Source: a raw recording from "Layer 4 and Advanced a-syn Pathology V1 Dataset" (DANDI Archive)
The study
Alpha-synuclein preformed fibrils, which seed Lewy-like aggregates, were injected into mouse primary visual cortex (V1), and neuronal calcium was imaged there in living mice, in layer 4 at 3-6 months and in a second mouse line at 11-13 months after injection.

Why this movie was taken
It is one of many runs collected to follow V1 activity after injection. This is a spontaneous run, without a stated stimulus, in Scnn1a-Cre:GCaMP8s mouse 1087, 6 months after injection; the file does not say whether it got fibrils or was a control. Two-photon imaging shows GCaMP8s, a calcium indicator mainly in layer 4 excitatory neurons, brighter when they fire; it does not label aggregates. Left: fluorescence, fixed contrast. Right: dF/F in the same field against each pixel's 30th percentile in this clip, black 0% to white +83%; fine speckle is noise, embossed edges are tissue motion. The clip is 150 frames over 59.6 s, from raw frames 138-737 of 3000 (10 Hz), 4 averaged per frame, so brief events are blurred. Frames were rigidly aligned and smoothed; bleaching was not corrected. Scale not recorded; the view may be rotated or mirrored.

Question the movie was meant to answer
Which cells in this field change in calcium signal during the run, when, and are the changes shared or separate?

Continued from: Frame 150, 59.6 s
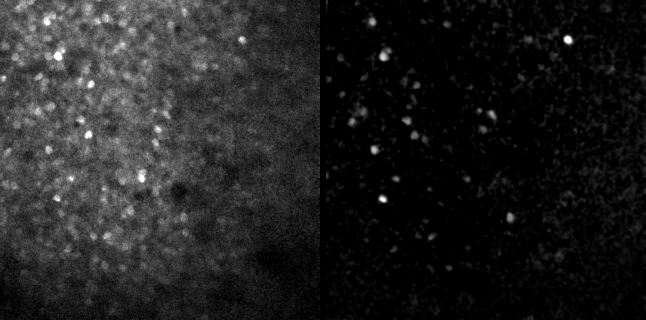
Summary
Layer 4 excitatory neurons in V1 receive thalamic input and excite one another, while inhibition restrains them. Spikes open calcium channels and GCaMP8s brightens; when firing slows, calcium is cleared and the signal falls. Here, without a stated stimulus, activity stayed sparse and moved between scattered subsets. About two dozen somata were elevated at 0 s. A lower neuron stayed active for the first seconds, weakened to 8.0 s, and was strong again by 8.8-10.4 s. A few cells strengthened together near 4.0 s and many more at 17.2 s, with a field-wide peak at 17.6 s, but then diverged. The network fell nearly silent at 21.2-22.8 s, and the lower field stayed mostly quiet until about 47 s, apart from a short spell near 31-33 s. Upper-field cells led at 24.4-25.6 and 34-35.6 s, and other upper and central cells near 38-40 s. After dips at 43.6, 45.2 and 46.8 s, some early cells returned by 49.6 s; at 59.6 s sparse-side and densely labelled cells were active. Signal between somata rose and collapsed repeatedly, often out of step with the cells, though focus shifts contributed.

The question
The movie answers this partly. Scattered individual somata change, mostly on separate schedules: the strongest cells at 0, 10.4, 25.6, 35.6 and 59.6 s are largely different, while about a third of those at 0 s are strong again at 49.6 s. Sharing is clearest at 17.2 s, when 11 cells jump above their surroundings in 0.4 s against fewer than 2 in an average frame; it is weaker at 4.0 and 24.4 s, and the cells end at different times. Whether shared input causes this is unresolved, because averaging to 0.4 s blurs onsets and focus shifts can brighten or dim many cells together. Field brightness was also about 5% higher before 21 s and did not recover, so with uncorrected bleaching and one fixed baseline, early frames may look more active than they were. A steadily active cell would look quiet against its own baseline. Treatment effects cannot be judged.

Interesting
First, the active population changed near 21 s and partly changed back near 47 s: lower-field cells were elevated about 24% of the time before, 3% between and 10% after. A slow change of arousal or input could do this. However, little-active somata also altered slightly and partly reverted, so a small lasting shift of the imaging plane probably contributes. Confidence in the change is high, in its cause low. Record pupil and running over the full run, with a calcium-independent fluorophore to track focus.

Second, close neurons sometimes took turns, as at 12.8-16.8 s, but this does not exceed chance: after subtracting local background, close pairs were neither more alike nor more opposed than time-shifted traces. Longer recordings could show whether weak local coupling exists.

Third, some somata stayed bright for seconds, including the top soma from 23.2 to about 28.4 s. Sustained spiking is likely. Slow calcium clearance is possible, but in another fibril model, imaged in layer 2/3 of somatosensory cortex, transients were larger with unaltered kinetics (PMC8643497). Confidence is moderate. Use targeted electrical recording with imaging, then compare decay times between known fibril and control mice, relating each cell to aggregates by later histology.

